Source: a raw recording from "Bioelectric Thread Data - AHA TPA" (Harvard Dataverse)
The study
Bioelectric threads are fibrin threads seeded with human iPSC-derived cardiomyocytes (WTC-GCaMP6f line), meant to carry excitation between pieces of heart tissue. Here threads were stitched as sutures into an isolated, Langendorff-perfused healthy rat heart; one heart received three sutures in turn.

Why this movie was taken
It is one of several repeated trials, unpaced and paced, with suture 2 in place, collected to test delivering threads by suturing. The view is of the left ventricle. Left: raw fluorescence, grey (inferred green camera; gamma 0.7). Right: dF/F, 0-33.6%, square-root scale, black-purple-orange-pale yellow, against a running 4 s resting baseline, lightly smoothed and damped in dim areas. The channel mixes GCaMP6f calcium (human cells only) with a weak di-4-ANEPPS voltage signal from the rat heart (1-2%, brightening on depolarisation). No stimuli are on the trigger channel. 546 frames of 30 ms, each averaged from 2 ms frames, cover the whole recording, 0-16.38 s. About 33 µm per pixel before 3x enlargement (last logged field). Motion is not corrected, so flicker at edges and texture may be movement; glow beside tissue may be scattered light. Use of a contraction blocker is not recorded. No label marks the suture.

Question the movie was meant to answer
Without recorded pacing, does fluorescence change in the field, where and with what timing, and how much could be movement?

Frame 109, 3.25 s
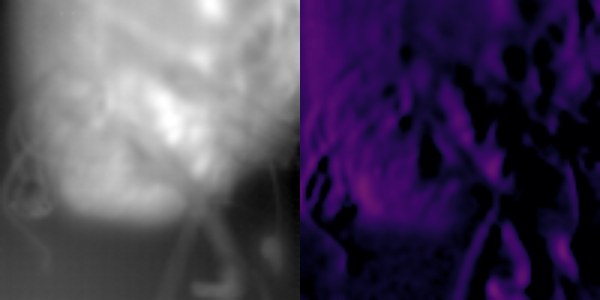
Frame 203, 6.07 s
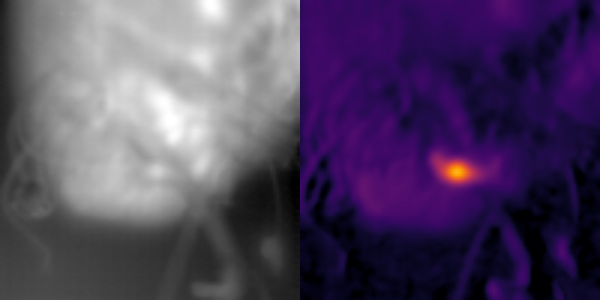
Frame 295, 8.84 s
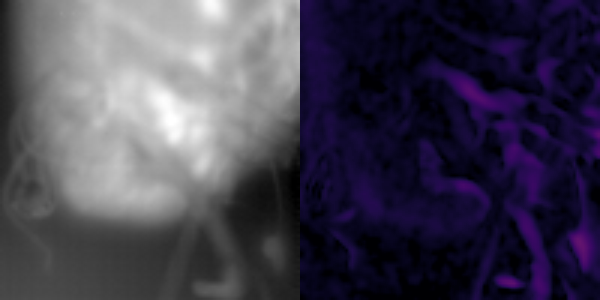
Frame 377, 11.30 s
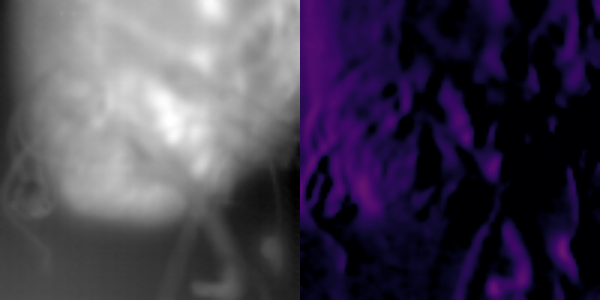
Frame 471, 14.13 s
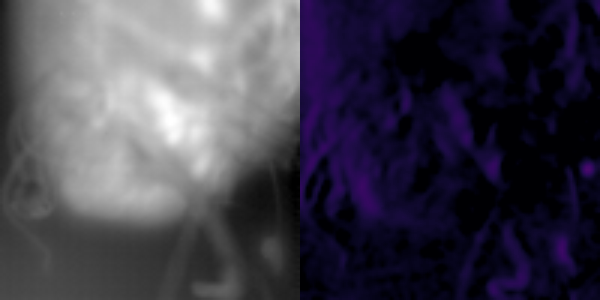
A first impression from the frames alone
The graft wave stalls at a narrow, dim waist, then crosses the hanging thread quickly, the same way both times. Seen: the groove is bright at 6.07 and 9.80 s while the hanging strand is still dark. By 6.52 and 10.25 s the whole thread is lit, with a thinner, dimmer neck between the groove segment and the broader hanging segment in both firings. The arm of the groove segment pointing away from the junction lights early, so the hold-up lies on the junction side. The frame notes put the onset-to-hook delay at about 0.35 s in both firings, although they began at different host phases, so the delay belongs to the thread and not the host beat. Known: a narrow strand feeding a larger cell mass can delay or block conduction through source-sink mismatch. Inference: the wall exit may be such a bottleneck, where a suture graft could fail. Alternatives are a loop hidden in the wall, tissue dimming the signal over the neck, or separate cell groups firing with a delay.

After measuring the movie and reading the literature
Graft wave pauses near the heart wall exit
In both firings of one movie, the calcium wave in a heart-cell thread stitched into a rat heart takes about 0.17 s to pass a quarter-millimetre stretch near where the thread leaves the wall, but the stretch is not measurably narrower, hidden thread could explain the pause, and no other trial shows it clearly.

What cannot be tested comes first: the thread's hidden path and its cell cover at the junction. And what came out against: of four firings in other movies where both parts of the thread light, none shows the stall.

In this movie the human-cell thread fires twice, about 3.6 s apart, while the rat heart beats every 0.36 s. Each firing starts in a groove on the wall and ends in the strand and hook hanging below it. The first reader proposed that the wave stalls at a narrow, dim waist between them.

The stall is real in 2 of 2 firings here. The wave covers the groove's far arm at about 5 mm/s, needs 163 and 176 ms for 0.26 mm at the junction end, then runs down the strand at about 15 mm/s, close to the frame limit. Thresholds from 10 to 50% agree, and so does the raw panel without the running baseline. A simulated uniform wave, blurred and averaged to 30 ms, does not give such a step; a simulated step does. The total to the hook is about 0.31 s, not 0.35 s.

The waist is not confirmed. The neck is no narrower in a blurred image. It is about half as bright as the strand, but an equally dim spot above the hook has no comparable pause. The hold-up also comes before the broad strand, not at the broadening as source-sink mismatch predicts.

The other trials limit the claim. In 017 the groove leads the strand by about 0.13 s in two firings, but over 0.58 mm, which is the groove's own slow speed. In 013 and 014 the strand top lights first and the wave reaches the inner groove 17-52 ms later, without a stall. First light lies in different places between trials. In one of seven assessable firings (017 at 0.65 s) the strand fires and the groove stays silent with no shift of the field; this may be block or refractoriness. In 016 the groove cannot be judged; 012 shows no firing.

My explanation is a poorly coupled or cell-stripped stretch near the wall exit, or extra hidden thread, about equally likely. The record says suturing shears cells off. Only 0.8-2.6 mm of hidden thread would give the delay, though the fast opposite crossing in 013/014 speaks against a simple loop.

No source paper was found and the record reports no local delay. Slow or variable graft activation and delays at geometric transitions are known, and the nearest thread study reports average speeds in a dish. What remains new is one local step, in one trial of one suture in one heart.

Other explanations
1. Hidden bite or loop in the wall (about 35%). For: 0.17 s needs about 0.8 mm at the groove speed or 2.6 mm at the strand speed (inference); groove and strand appear as separate lit pieces in 013, 014 and 017. Against: a fixed path should delay waves from strand to groove equally, yet 013/014 cross in 17-52 ms, unless their focus lies inside the hidden part. Not excluded; this is the finding's own refutation condition.

2. Source-sink mismatch at a narrow-to-wide expansion, as first proposed (about 10%). For: the segment is dim, and the faster opposite crossing in 013/014 is compatible with direction dependence. Against: no narrowing in 0.03 mm pixels blurred to about 6 px, the step lies before the expansion, and the second dim spot has no stall.

3. Separate groups, or a focus that moves or lies deep (about 15%). For: first light differs between trials: groove centre in 011, inner groove in 017 (2 firings), strand top in 013/014. Against: intermediate onsets through s=20-34 in 011, at 42, 102-118, 159-186, 189-200 and 209-210 ms for s=20 to 28.

4. Motion, scattered light, baseline, averaging (<5%). Against: the raw-panel step and the forward simulation; signals of 5-33% against host and motion changes mostly below 1%. Scattered light is excluded for s=26-34, not for s=20-24.

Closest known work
Nearest opened: PMC6004416, human pluripotent-stem-cell cardiomyocytes on fibrin microthreads meant as sutures; calcium-derived speed 3.7 cm/s at day 7, 24 cm/s at day 21. Same kind of thread and signal; differs: in a dish, averages between 2-3 regions, no suturing and no local delay in the passages read; speeds here are lower. Left as new: a local 0.17 s step near the wall exit of a stitched thread, in one trial.
PMC6610482 (opened): iPSC atrial-like sheets with a narrow isthmus; delay and block distal to the narrow-to-wide interface at high pacing rates, 1:1 conduction at 4-5 Hz. Same proposed mechanism; differs in geometry, rate (here seconds between firings) and location (hold-up before the wide part).
PMC7523067 (opened): human graft in guinea-pig heart; slow conduction, partial coupling, activation varying beat to beat. Same: slow and variable graft activation; differs: grown-in graft, no suture.
PMC4498815 (opened): human grafts in rat heart with GCaMP3; epicardial patches beat uncoupled. Same: graft independent of host; differs: no local delay in the passages read.
PMC5003011 (abstract only): mesenchymal stem cells on fibrin sutures in rat infarct.
PMC10528042 (abstract only): fibrin fibres meant to restore AV conduction.

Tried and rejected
Constant-speed propagation with blur and averaging: rejected by simulation. Running baseline as cause: rejected, same step in the raw panel. Scattered-light mixture: rejected for s=26-34, undecided at s=20-24 where both models fit poorly. Narrow waist: width not reduced. Dimness as sufficient cause: rejected by s=52. A fixed delay in every trial: rejected. My earlier claim that the 017 lag repeats the stall: withdrawn, as the gap there is crossed at groove speed. My earlier 20% onsets for first light in 013/014 came partly from weak pixels open to the host beat; replaced by t50 at points above 2%. 013/014 as retrograde conduction from the hook: dropped, the strand top lights before the hook. The roughly 1% groove spot in 016 that leads the strand was not used: a dark band covers the region and beat changes are of similar size; if real it would be two more groove-first firings. Frame duplicates: no identical consecutive rendered frames. Not runnable: original 2 ms frames, 3D anatomy, connexin 43.

